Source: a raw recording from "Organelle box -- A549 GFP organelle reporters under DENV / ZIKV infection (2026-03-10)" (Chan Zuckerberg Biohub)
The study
Live A549 human lung adenocarcinoma cells, each well carrying one GFP-tagged organelle marker (NPM1, H2BC21, ACTB, SLC3A2 or G3BP1), were imaged in 3D every 6 hours on a spinning-disk confocal, either uninfected (two replicate wells) or infected with Dengue or Zika virus. Filming began a few hours after virus was added to the infected wells; no dose is given.

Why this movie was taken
It is one field from uninfected control well A2, for comparison with infected fields carrying the same marker. It was not chosen for any event and may be uneventful. Left, grey: GFP-tagged H2BC21, a chromatin marker, as a maximum projection that may not span the cells' whole depth, shown with gamma 0.7; the brightest parts can saturate. Right, grey: label-free phase of the same field, one plane. Scale 0.353 µm per pixel. Only 4 frames, at 0, 6, 12 and 18 h after the first, so cells can move, divide or detach unseen between frames. Contrast is fixed; bleaching, drift and focus are uncorrected. No channel reports infection.

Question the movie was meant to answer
Without virus, how do the chromatin signal, cell shape and cell number in this field compare from frame to frame over 18 h, and does anything change?

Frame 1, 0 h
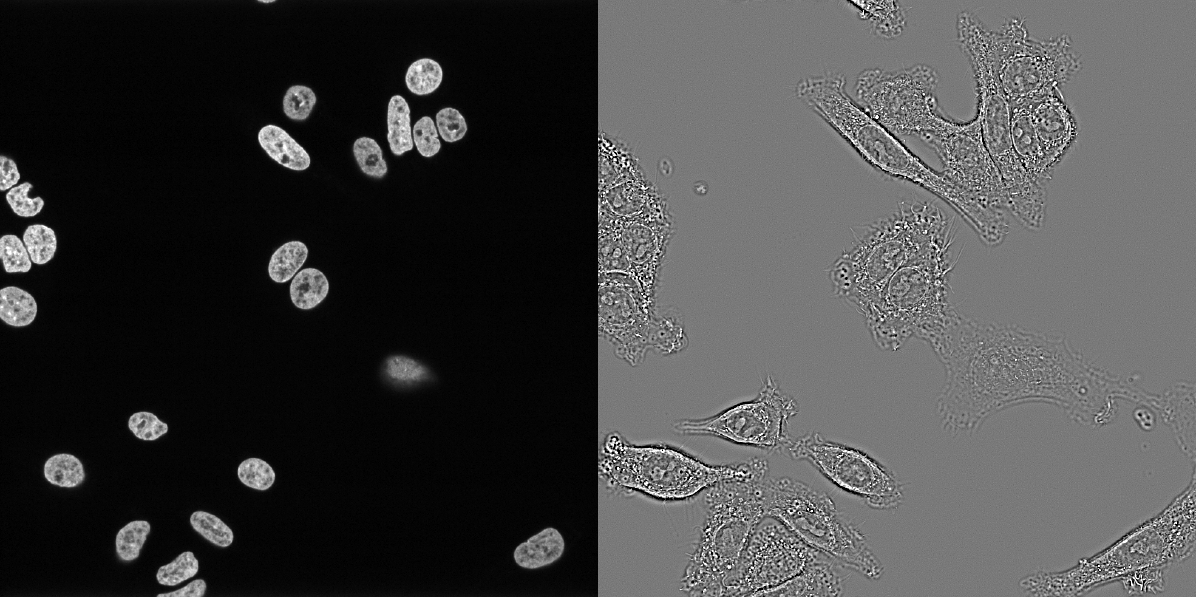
A549 cells are lung adenocarcinoma epithelial cells that crawl, form loose islands and divide roughly once a day in culture. H2BC21 is a core histone H2B, so its GFP tag follows DNA packaging: textured in interphase, compacted into chromosomes in mitosis, and collapsed into dense lumps in apoptosis. Dengue and Zika replicate on ER membranes in the cytoplasm, so any nuclear effect would probably be indirect, through stress, cell-cycle changes or death. This uninfected well sets how much chromatin, shape and number vary without virus.

The population is sparse, adherent and apparently healthy. About two dozen nuclei are visible, all apparently in interphase: smooth-edged chromatin surrounds dark gaps, the larger ones probably nucleoli, which contain little DNA, while small bright spots suggest compact heterochromatin. No nucleus shows mitotic chromosomes or apoptotic fragments. Nuclear shape already varies, with one deeply notched nucleus in the island at the left edge and another drawn to a point, as is common in cancer lines.

In phase, spindle-shaped cells lie among flat, spread ones with ruffled or spiky margins, consistent with active adhesion and migration. The broadest, thinnest cell has a dim, blurred nucleus, perhaps lying partly outside the projected depth rather than having less histone.

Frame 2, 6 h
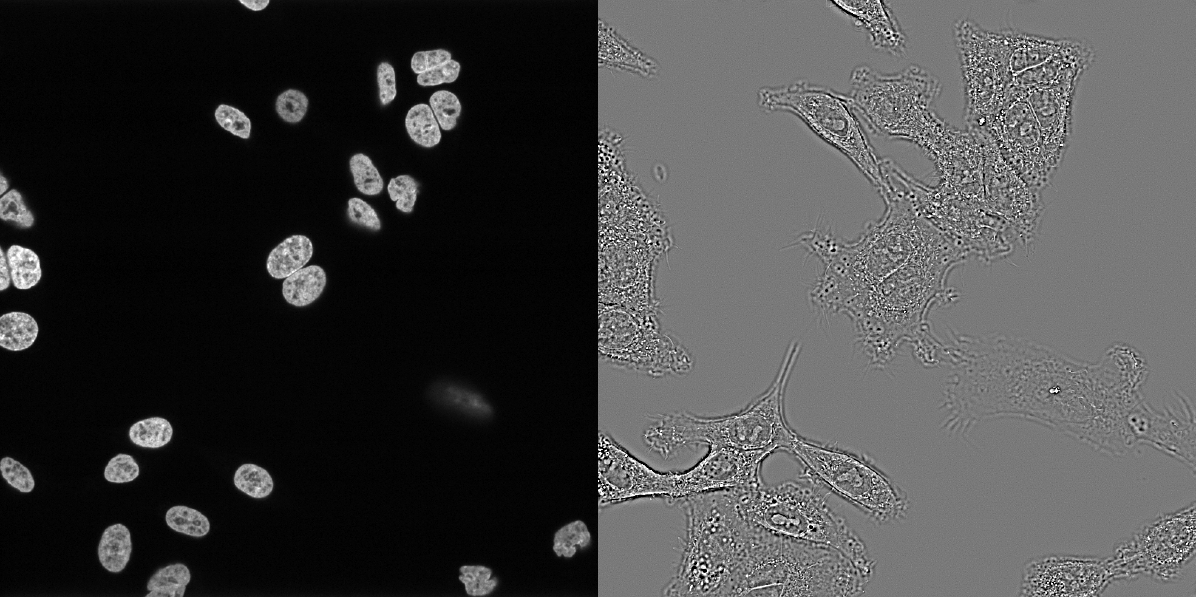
The population is growing by division and rearranging by migration, with no sign of death. Visible nuclei rise from about 24 to 28, although traffic across the field edges makes the exact gain uncertain. Two likely divisions stand out. At lower right, one elongated cell with a large nucleus is replaced by two shorter cells joined at a narrow contact, each with a smaller, lobed nucleus. At lower left, a plump spindle cell is likewise replaced by two cells still linked by a narrow stalk, and its nucleus of about 180 µm² gives way to two of about 130 µm². In the upper island, about seven nuclei have become ten. The long spindle cell there is shorter and its nucleus smaller, so it may have divided too, but movement between frames prevents secure lineage tracing.

All chromatin is again interphase-like, so any mitosis finished unseen; in human cells it typically takes about an hour. The central pair stayed together while their nuclei enlarged by roughly 10 to 15%, consistent with cell-cycle growth or flattening. Elsewhere, one cell extends a long, thin process and the islands have closed into new contacts. In the lower-left island, one flat cell has gathered a cluster of round bodies about 1 µm across, and its neighbour has a few beside the nucleus, an early change in their vesicles or droplets. The broadest cell's nucleus moved and dimmed further, again probably from its depth.

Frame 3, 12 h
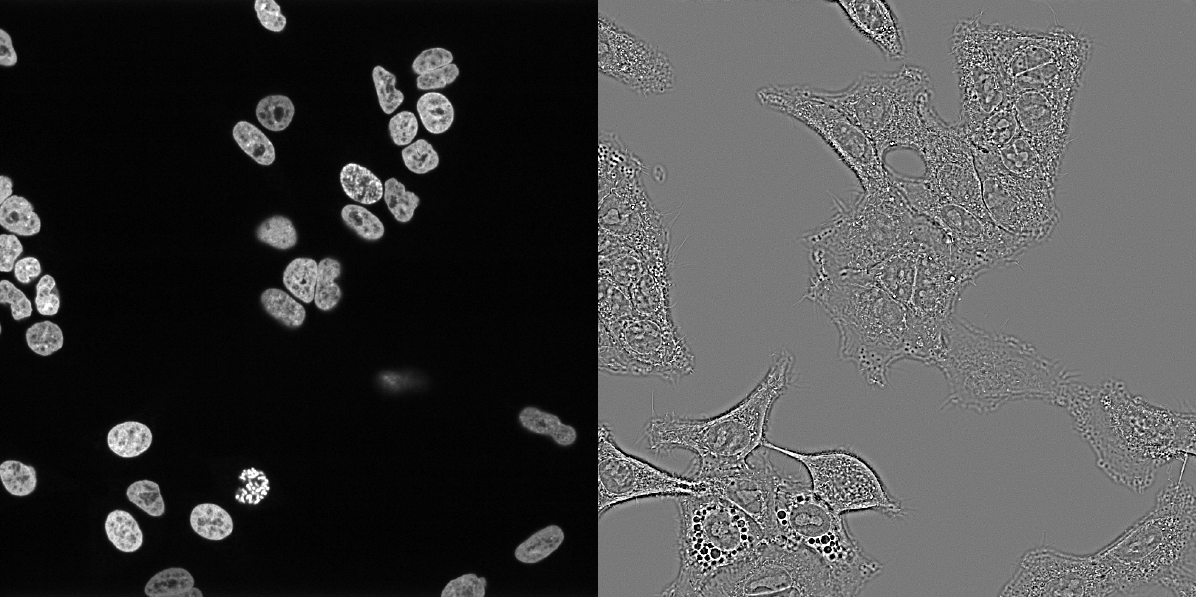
The population is still proliferating, and one cell is now caught in mitosis. In the lower-left island, a smooth interphase nucleus has become bright, separate chromosomes in an open ring, typical of prometaphase, when spindle microtubules are capturing them. Its cell has pulled in to a compact teardrop tethered by a thin strand, consistent with mitotic rounding. In the upper island, one nucleus has intact edges but coarse, bright chromatin clumps, probably prophase. Visible nuclei rise from about 28 to 35. The central pair has become a cluster of four and small, lobed nuclei appear in the left-edge island, suggesting unseen divisions as well as cells moving in. Of the likely daughters at lower right, the one wholly in view now has a smooth, oval nucleus, as expected as a nucleus re-expands after mitotic exit; the other is cut off by the field edge.

The two cells beside the mitotic one that held small round bodies at 6 h are now packed with them around the nucleus, many 1.5 to 3 µm across. The bodies are dark with bright rims, whereas nucleoli in the same cells are bright. Lipid droplets have a high refractive index (PMC6027917) and should contrast the other way, so these are probably fluid-filled vacuoles such as swollen endosomes or macropinosomes, though one focal plane cannot settle it. Their chromatin looks normal, so this is not obvious death, and it shows that such bodies can arise without virus.

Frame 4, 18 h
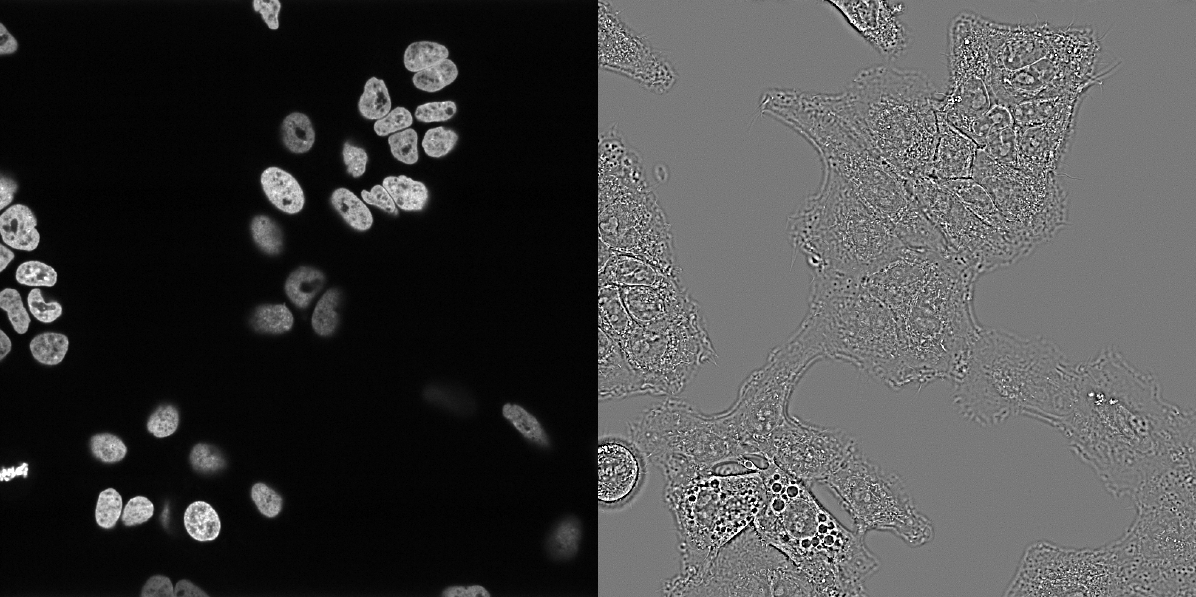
The population keeps dividing and spreading. At the left edge a cell has rounded into a sphere, and its H2BC21 is packed into a dense, uneven bar, probably a metaphase plate seen edge-on. The earlier prometaphase figure is gone and small interphase nuclei lie nearby, so that cell probably finished dividing. The large nucleus of its spindle-shaped neighbour, about 200 µm², also seems to have been replaced by two of about 145 µm². The coarse, clumped nucleus in the upper island has given way to two small nuclei, one of them lobed, which supports the prophase reading. Visible nuclei rise from about 35 to just over 40.

The two vacuole-filled cells persist with interphase chromatin, so these bodies did not signal imminent death. The vacuole mass on the left now surrounds two small nuclei lying side by side where one large nucleus was; that cell may have divided, or failed to separate, while vacuolated, but a neighbour's nucleus could also have slid over it. In the other cell the largest vacuoles reach roughly 3.5 µm, perhaps by fusion or further swelling.

The upper and lower-left islands are now bridged by spread cells. The central four nuclei stay together but look dimmer and blurred, as do others in flattened cells: about 13 nuclei are now dim, against one or two in each earlier frame, while the brightest interphase nuclei are nearly unchanged. That pattern fits nuclei settling out of the imaged depth or focus rather than histone loss or general bleaching.

Over 18 h without virus, visible nuclei rose from about two dozen to just over 40, with no apoptotic fragmentation in any frame; edge traffic and unseen divisions leave the true growth rate uncertain.

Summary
A549 cells duplicate their DNA and histones in interphase, compact the chromatin into chromosomes for mitosis, then reattach and spread. H2BC21 follows that packaging, while phase shows adhesion and shape. At 0 h, about two dozen interphase nuclei lay in loose islands of spindle-shaped and spread cells. By 6 h there were about 28, and two elongated cells, one at lower right and one at lower left, had each been replaced by a probable daughter pair still joined at a narrow contact. Two neighbouring cells had begun to gather small round bodies. At 12 h, about 35 nuclei included a prometaphase ring in a contracted cell and a coarse, probably prophase nucleus, and the two neighbours were packed with larger, probably fluid-filled vacuoles. At 18 h, just over 40 nuclei were visible. A spindle-shaped cell at the left edge had probably rounded into the sphere carrying a metaphase-like bar, and both earlier mitotic figures were gone, with small interphase nuclei near each site. Spreading cells bridged the upper and lower-left islands. No frame showed apoptotic fragmentation.

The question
The movie answers this partly. Cell number clearly changed: visible nuclei rose in every interval, from about 24 to just over 40. If entry and exit at the edges balanced, that implies doubling in roughly 23 h, close to a published 23.6 h for untreated A549 (PMC7781920). But nuclei touching the field edge rose from about 5 to 10, so some gain is probably inflow; those clear of the edges, 19 to about 30, suggest nearer 27 h. Nearly all chromatin stayed interphase-like in all four frames; the exceptions, at 12 and 18 h, fit normal mitosis. Many nuclei dimmed and blurred at 18 h while the brightest stayed nearly constant, which fits depth or focus, so brightness cannot measure histone. Shape changed through spreading, new contacts and mitotic rounding, most clearly between 0 and 18 h, and vacuoles that were small at 6 h became prominent in two cells by 12 h. Division rate, lineage and brief deaths remain unresolved at 6 h spacing. One field cannot represent all controls.

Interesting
1. Two adjacent cells gather small round bodies by 6 h, are packed with large ones by 12 h and keep them at 18 h, with interphase chromatin. The bodies are dark where nucleoli are bright, which favours fluid-filled vacuoles, such as swollen endosomes or macropinosomes, over high-index lipid droplets. Two other uninfected fields showed no cells like them, so this looks like a rare local response, perhaps to stress. I am confident they are real, moderately so that they are fluid-filled. Neutral-lipid dye, LAMP1 labelling and dextran uptake would separate these.

2. Lobed or notched nuclei recur, and the probable daughters' nuclei at lower right are lobed at 6 h, while the one fully in view at 12 h is smooth. Lobing may often reflect recent mitotic exit, before the envelope and chromatin fully expand, but the deep notch at 0 h could be a lasting lamina defect. Confidence is low to moderate. Imaging every 5 minutes with a lamin marker would tell.

3. The broadest, thinnest cell seems to keep one dim nucleus that shifts back and forth between frames, without evident division. It could be slow-cycling or senescent, or simply long in interphase. Confidence is low, since identity is inferred. Full-depth stacks, longer tracking, EdU and p21 staining would test this.

